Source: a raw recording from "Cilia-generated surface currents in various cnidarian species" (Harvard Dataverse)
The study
The authors filmed live cnidarians from many groups (corals, anemones, corallimorpharians, zoanthids, octocorals, hydrozoans, scyphozoans, cubozoans, a staurozoan) after applying a concentrated suspension of fluorescent beads, to trace any water movement along the body surface. There are usually three specimens or colonies per species; no treatments or controls are recorded.

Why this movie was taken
It is one recording in that survey, showing live Eudendrium sp., specimen #3, a hydroid with tentacled polyps on stalks. Beads are 1-5 µm; when they were applied is not recorded. This is magnified colour-camera video under red fluorescence lighting. Beads are bright dots, clumps or clouds, and discs when out of focus; glow makes them look larger than they are. Cilia are not labelled and no tissue stain is recorded; tints depend on the lighting. The round black border is the edge of the optics. Orientation and µm/pixel are unknown. The excerpt has 300 frames, 0.0667 s apart, from 27.0 to 47.0 s of a 124 s video, chosen for a steady view; one frame in 2 kept, shrunk 2.25x, dark margins cropped. Beads can also move by sinking, leftover flow or the animal's own movements, and can stick in mucus; whole-view shifts and focus or brightness changes can come from the camera or operator.

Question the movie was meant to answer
Do beads near the animal's surface move, and if so where, in what direction, and independently of the animal's own movements?

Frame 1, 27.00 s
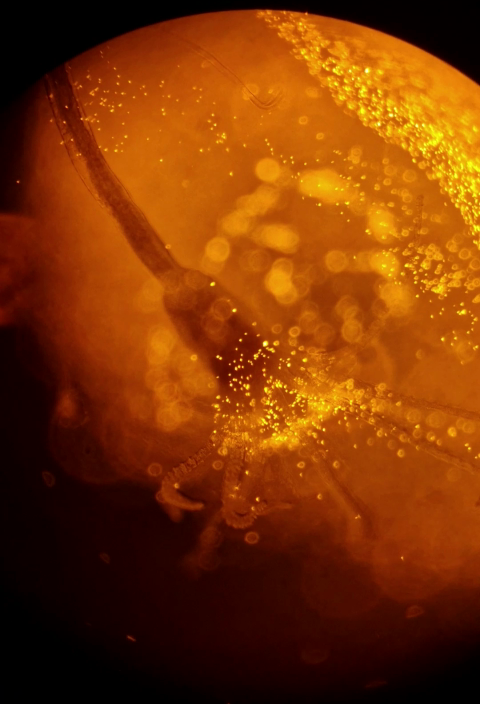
This hydroid polyp is a hydranth on a slender stalk, where a darker living tube (the coenosarc) runs inside a thin, transparent chitinous sleeve, the perisarc. The stalk widens into the dense body, which houses the gut and ends in a ring of tentacles. In *Eudendrium* these encircle a trumpet-shaped hypostome bearing the mouth, which I cannot resolve here. The tentacles catch prey with stinging cells, and muscular epithelia bend and shorten them. In hydroids generally, flagellated gastrodermal cells help circulate fluid inside the gut and stalk, but beads outside would not report that flow. They test whether the outer surface moves water, by cilia or otherwise, or whether beads merely sink, stick or get carried by moving tentacles.

The polyp has its tentacles partly spread: several reach away from the body, while others curl at their tips, with a beaded texture that probably reflects clustered stinging cells. Beads crowd around the distal body and tentacle bases, whereas the stalk carries few, and a dense bank lies well away from the polyp. Mucus capture, settling or earlier flow could each explain this pattern. One frame shows where beads are, not whether the polyp is moving them; large soft discs are out-of-focus beads or clumps at other depths.

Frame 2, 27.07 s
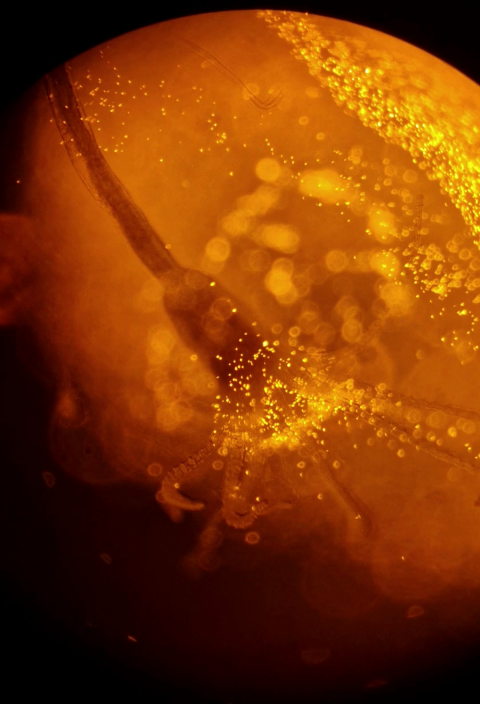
The polyp holds its posture over this fifteenth of a second: the curled tentacles, the body and the stalk keep their outlines, so no twitch or contraction is under way. The beads crowded around the tentacle bases keep essentially the same arrangement, and those along the outstretched tentacles show no clear displacement relative to the tissue.

This stillness does not yet rule out a surface current. Cilia in other animals commonly drive water at tens to hundreds of micrometres per second, which would carry a bead only a few to perhaps several tens of micrometres in this interval. Without a known scale, I cannot say whether the smaller steps would be visible. Beads held in mucus would also stay put while water moved past them. Longer tracking of loose beads close to the polyp, compared with those farther away, is needed to separate these possibilities.

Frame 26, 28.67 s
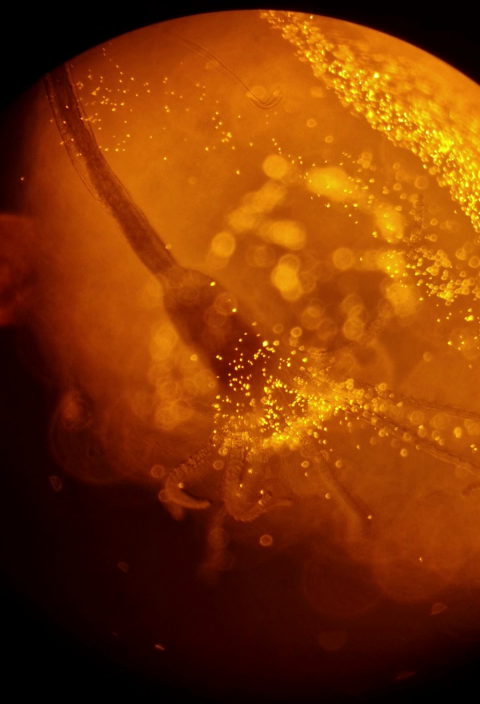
The water around the polyp is drifting, while the polyp's body holds still within it and at least one tentacle moves on its own. Over 1.6 s, the stalk, the body and the beads packed around the tentacle bases keep their places, so those beads are probably stuck in mucus or on the epithelium. Loose particles beyond the curled tentacles travel toward the side where the long tentacles reach, and the farthest move several times faster than those near the tentacles. Out-of-focus clumps beside the body move together, slowly, without streaming along its surface.

This gradient fits leftover or outside flow slowed by friction near the animal. A cilia-driven current is usually fastest beside the tissue that drives it, as on black corals [PMC13319206], although particles at different depths make this comparison imperfect, and a weak surface current could still be hidden.

The first curled tentacle shifts slightly with the drift, which drag could explain. The second does not simply follow: beads stuck near its curled end rise toward the crown by over half a tentacle width, mostly across the drift. Contraction of epitheliomuscular cells is a likelier cause than drag, though tilt could look similar. A blurred lower tentacle is also starting to swing with the drift.

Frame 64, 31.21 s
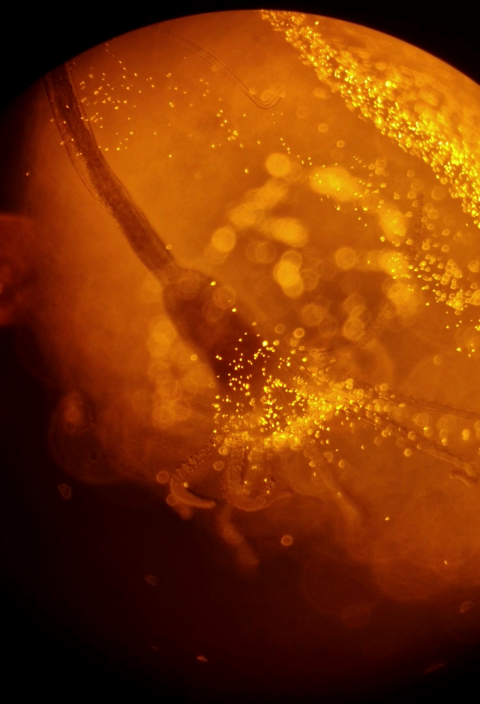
One of the polyp's lower tentacles, out of focus behind or in front of the curled pair, swings steadily toward the side where the long tentacles reach. Its base stays put while its outer part travels farthest, and it neither snaps nor clearly shortens. The water drifts the same way, so drag may be bending it passively. However, its tip covers about twice the distance of the nearest loose bead, so slow contraction of epitheliomuscular cells along one side is also plausible. Its different depth could place it in faster flow, leaving the cause open.

Two other tentacles move in ways the drift does not explain. The second curled tentacle keeps drawing up toward the crown, by about one tentacle width and mostly across the flow. A long tentacle ends in a hook, now clearly visible, whose tip retreats against the flow. Slow muscular shortening or curling would account for both, with tilt as the alternative.

The drift persists with the same gradient: particles farthest beyond the tentacles move most, those just beyond them about half as far, and those between the tentacles less still. Beads at the tentacle bases and on the body remain held. Thus the surface still shows no distinct current of its own, which continues to favour outside flow slowed by friction near the animal.

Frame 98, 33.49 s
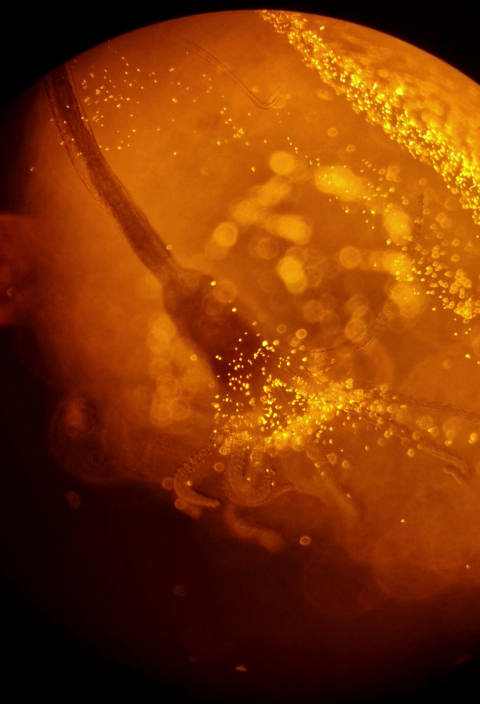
The out-of-focus lower tentacle keeps swinging until its outer part lies roughly along the drift. Its base remains anchored and its visible length does not shrink, so this is bending rather than whole-tentacle shortening. A flexible, tethered tentacle would align this way under drag. However, its tip again travels nearly twice as far as the closest loose bead, which passes almost straight along the drift. Unless the tentacle lies in a faster layer of water, drag alone would struggle to explain that, so one-sided contraction of epitheliomuscular cells seems somewhat more likely. The slow, steady pace does not look like a prey-capture flick.

Loose particles still move fastest farthest from the polyp, but their paths now also spread slightly: those on the stalk side veer away from those beyond the tentacles. Flow diverging around the polyp or differing with depth could produce this. Beads on the body and tentacle bases stay fixed, with no visible surface transport.

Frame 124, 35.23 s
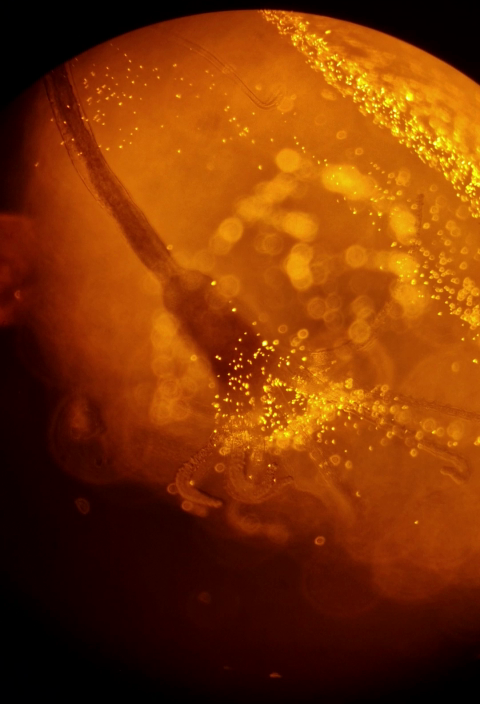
The polyp's out-of-focus lower tentacle has nearly finished its swing. Its base stays anchored while its outer part moves only a little further into line with the drift, now covering less distance than the loose bead just beyond it. Slowing as it aligns is what a flexible, tethered tentacle would do under drag. This weakens my earlier leaning toward one-sided muscle contraction, although an active bend reaching its end would look similar.

Particles farthest from the polyp still travel more than twice as far as that nearby bead. Loose beads and out-of-focus clumps on the other side of the body advance more slowly, most edging slightly toward the stalk side as they go, while the distant bank creeps along its own length. Beads on the hydranth and stalk remain fixed, probably held by mucus or direct adhesion. The drift therefore still looks external and slowed near surfaces, and I see no separate stream along the epithelium, although stuck beads cannot exclude a weak one.

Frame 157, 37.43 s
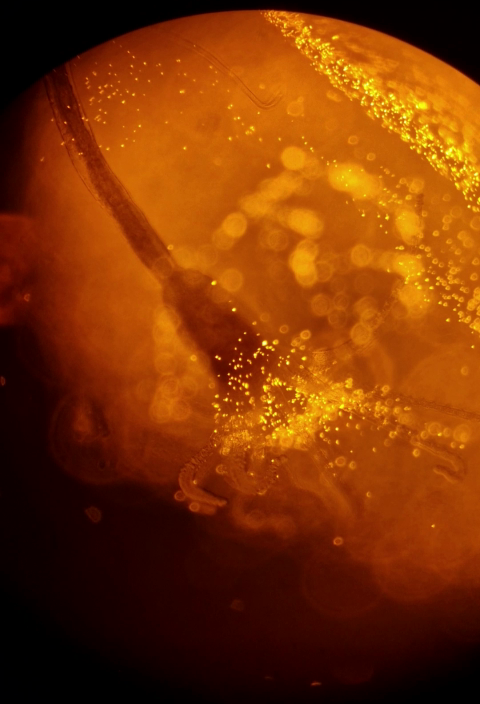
The polyp still holds its position while the surrounding water slides past, and two tentacles continue to move otherwise than the water does. Its body, stalk and packed tentacle-base beads stay nearly fixed over these 2.2 s. The first curled tentacle shifts slightly along the drift, as drag would predict. The second curled tentacle keeps rising toward the crown, across the drift, as its loop tightens and its free tip leaves focus. The hooked tip of the long tentacle backs up against the drift by about half a tentacle width. Weak epitheliomuscular contraction would explain both, though tilt could contribute. The blurred lower tentacle remains near its new alignment, which fits drag reaching balance with the tissue's stiffness, although a completed active bend remains possible.

The drift's divergence is now clearer: loose beads beside the stalk creep away from it, almost at right angles and far more slowly than the open water, rather than running along it, whereas several beyond the tentacles veer the opposite way as they advance. The farthest still travel two to four times farther than those near the tentacles. Outside flow parting around the polyp could explain this, as could layers at different depths. No beads follow the epithelium as a separate stream, so visible surface transport remains absent.

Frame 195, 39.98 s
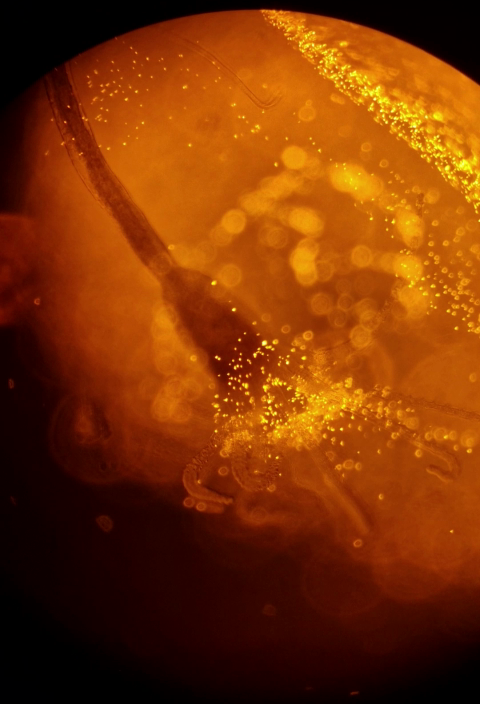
The polyp's lower tentacles change in different ways while the body and stalk hold still. The blurred tentacle that swung earlier is now curling: its basal half bends into a rounded curve as its outer part fades from focus, so either it is curling actively or it is tilting through the focal plane. Beside it, toward the long tentacles, a separate straight tentacle, present but blurred since the beginning, now looks sharp. This is probably a tilt into focus, and need not mean that it has lengthened.

The second curled tentacle keeps withdrawing slowly toward the crown, across the drift. The hooked tip on the long-tentacle side folds back more visibly, and the bend behind it retreats too, against the drift. Slow contraction of longitudinal epitheliomuscular fibres would explain that better than drag, though rotation could mimic it.

Beyond the tentacles the drift gradient persists. On the other side of the body the flow weakens: loose beads there slow to roughly half their earlier pace and briefly stall, and the large out-of-focus clumps almost stop. Because free beads and clumps slow in the same period, the simplest reading is that both ride the same fading water layer, although the clumps could also be tethered. Beads on the polyp remain held, with no distinct surface stream.

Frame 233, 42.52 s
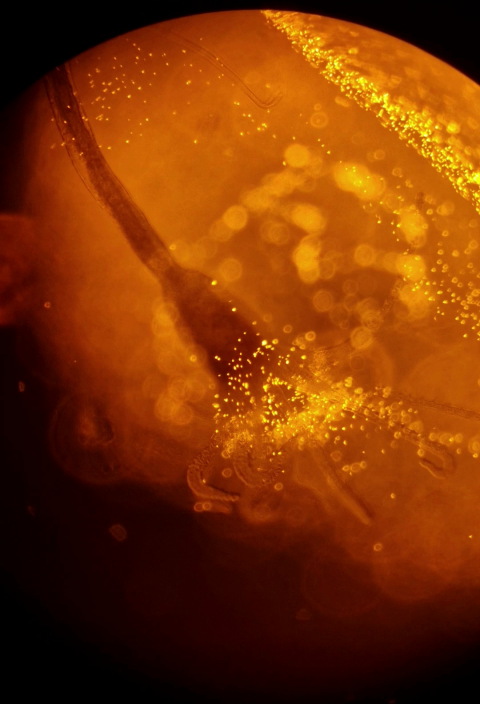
The polyp is adjusting individual tentacles slowly while its body and stalk hold position, so there is no whole-polyp contraction. The straight lower tentacle's tip rises toward the crown by about two-thirds of a tentacle width, almost directly across the drift, and covers a little under half the distance of the nearest loose bead. Drag along the drift would not produce that, so slight epitheliomuscular shortening or bending, or tilt, fits better. The tentacle that swung earlier keeps curling, its rounded curve now clearer although still out of focus, while the second curled tentacle draws its loop further up toward the crown. The hooked tip on the long-tentacle side retreats a little more against the drift, so flow alone is unlikely to drive it.

The large out-of-focus clumps edge forward together again, and the loose beads around them also pick up speed. That shared change supports a common, unsteady water layer on this side of the body, although the clumps move somewhat more slowly and could still be loosely joined by mucus. Beads on the hydranth remain fixed, and free particles beyond the tentacles still outrun those near it, again revealing no distinct surface current.

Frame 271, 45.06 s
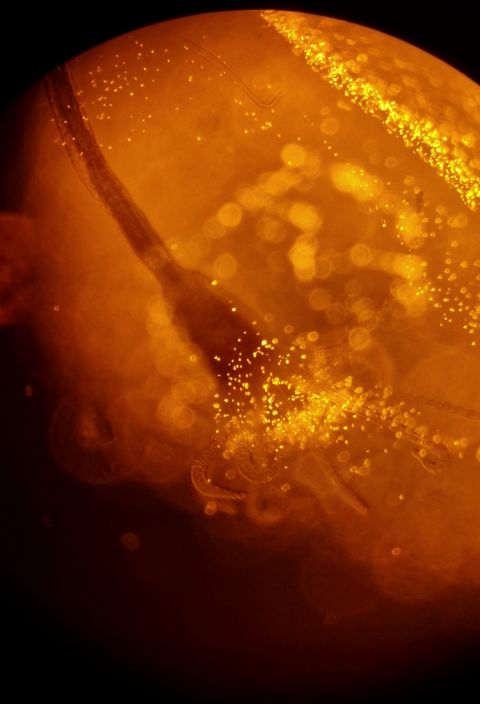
The polyp draws individual tentacles toward the crown while its body and stalk stay still. The straight lower tentacle's tip moves inward by nearly a tentacle width, mostly across the drift and slightly against it, and its visible length shortens. Drag from that flow cannot explain this, so contraction of longitudinal epitheliomuscular fibres seems the better explanation, though tilt could look similar. The hooked tip on the long-tentacle side retreats about one tentacle width, and the second curled tentacle also keeps withdrawing, whereas the first curled tentacle moves gently with the drift. These different directions argue against a movement of the whole polyp or the view. The tentacle that swung earlier now forms a sharper, C-shaped curl, coming into focus as it bends.

On the other side of the body the water itself falters. From about 43 to 44.5 s the large out-of-focus clumps slide back toward the stalk side, while loose beads near them stall or briefly reverse. By 45 s the drift there is resuming. Free beads share the reversal, so a change in the outside flow explains it better than clumps swaying on tentacles. The polyp's held beads do not shift with it.

Beyond the tentacles, far-off particles still move fastest, with only a modest slowing, so no surface current is evident.

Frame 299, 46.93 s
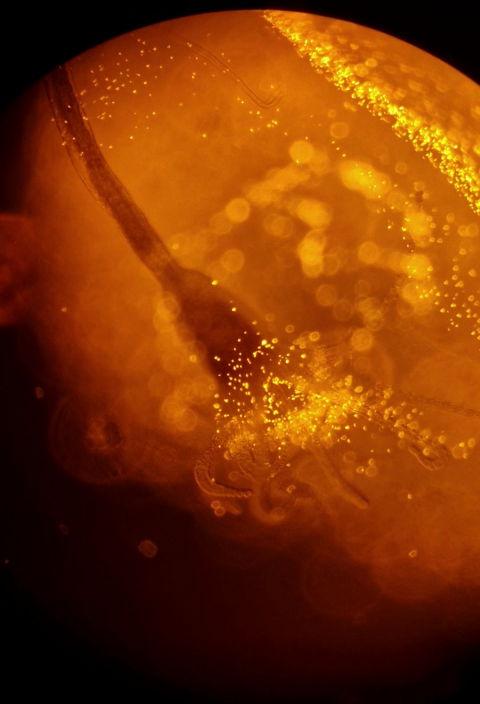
The polyp keeps adjusting its tentacles one at a time while its stalk, body and attached beads hold still. The straight lower tentacle's tip lifts steadily toward the crown, across the drift rather than against it, and its visible length shortens slightly. Flow along the drift would not readily produce that, so continued weak contraction of epitheliomuscular fibres is plausible, though tilt could mimic it. The second curled tentacle still withdraws a little, and the tentacle that swung earlier holds its C-shaped curl, now sharper. The first curled tentacle's tip and a bead beside it move gently with the drift, which drag explains; the hooked tip changes only slightly.

The outside flow on the other side of the body has recovered. The large out-of-focus clumps advance again, and loose beads nearby move with them at a similar pace. Because the clumps and free beads stall and restart together, a shared, unsteady water layer is the best reading. The clumps largely keep their arrangement, so mucus may also join them.

Particles farthest beyond the tentacles still cover about twice the distance of those nearer. The excerpt therefore ends favouring outside flow, with no distinct surface current seen; a weak ciliary one cannot be excluded.

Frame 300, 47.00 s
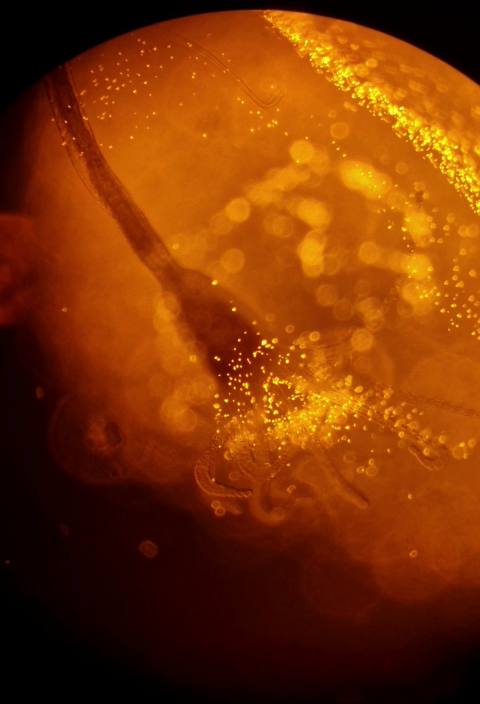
The polyp makes no resolvable movement in this last fifteenth of a second. Its body, stalk, curled tentacles and lower tentacle keep their outlines, so no fast twitch is under way, and the slow tentacle adjustments seen over earlier seconds would be too small to show in so short a step. Beads on the hydranth and around the tentacle bases keep their arrangement, as do the large out-of-focus clumps beside the body.

The loose particles farthest beyond the tentacles may have crept slightly along the earlier drift, but the shift is barely measurable and adds little to the gradient already described. The answer from this excerpt is therefore unchanged: most bead motion fits outside flow slowed near the animal, some tentacles probably also move actively, and no separate surface stream is visible. Because the beads on the epithelium are held, probably by mucus or adhesion, they cannot rule out weak ciliary flow just above it.

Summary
This *Eudendrium* polyp is a hydranth on a stalk sheathed in perisarc, with a tentacle crown for catching prey. Epitheliomuscular fibres bend and shorten the tentacles; the solid tentacles of some hydrozoans and other polyps have a core of large, vacuolated inner cells [PMC4524682], which probably helps them keep their length. From 27 to 47 s, the stalk, body and beads on the distal body stay in place, while water slides past toward the side where the long tentacles reach. Loose beads beyond the tentacles keep a fairly steady pace, generally faster farther out.

The tentacles do not move together. A blurred lower tentacle swings with the drift until about 35 s, then curls into a C. The first curled tentacle moves with the drift by about three tentacle widths, probably through drag. The second withdraws toward the crown throughout, by about four to five widths and mostly across the drift. A hooked tip on a long tentacle retreats against the drift from 28.67 s to the end. A separate straight tentacle, sharp from about 39.98 s, lifts its tip toward the crown. Slow contraction is the likeliest cause of these last three movements, although tilt may contribute.

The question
The movie answers partly. Beads near the animal do move independently of it: between 27.00 and 47.00 s, one loose bead passes about 13 tentacle widths along the drift beyond the tentacles, while beads on the body shift by less than a quarter of a width. Beads farther out move up to about twice as fast. Beads close to the tentacles creep. Those beside the stalk drift slowly away from it, almost at right angles, and none runs along it; paths diverge on the two sides of the polyp. This fits outside flow slowed near surfaces, though depth and sinking complicate it. Ciliary flow on black corals is instead fastest beside the tissue [PMC13319206]. No distinct stream follows the epithelium here. Beads on the distal body remain held, so weak ciliary flow cannot be excluded. Bead-application timing, scale and a polyp-free control are missing.

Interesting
1. Tentacles act individually. The second curled tentacle withdraws across the drift and the hooked tip retreats against it, while the first curled tentacle moves with it. This could mean local neuromuscular control, perhaps a response to beads. Moderately sure; tilt is possible. Test: film in still water with and without beads, then with a muscle relaxant such as excess magnesium.

2. Beads collect on the distal body and tentacle bases, but sparsely on the proximal body and stalk, throughout. Distal epithelium may be stickier, through mucus or discharged stinging cells, which could aid food capture. The pattern is clear; the cause is uncertain, since uneven delivery could produce it. Test: apply beads evenly, rinse, and stain mucus with lectins.

3. The flow on the far side of the body is unsteady. Large out-of-focus clumps and free beads there slow and speed up together; they nearly stall around 39 s, and from about 43 to 44.5 s the clumps, with loose beads near them, slip back before resuming. The bead beyond the tentacles slows only modestly at those times. The polyp's body does not move with these changes, so an outside driver is likely; a steady ciliary current would not be expected to behave this way. Fairly sure of the shared rhythm, less sure of its source. Test: track the same fluctuations in a dish without a polyp, and in a sealed chamber.

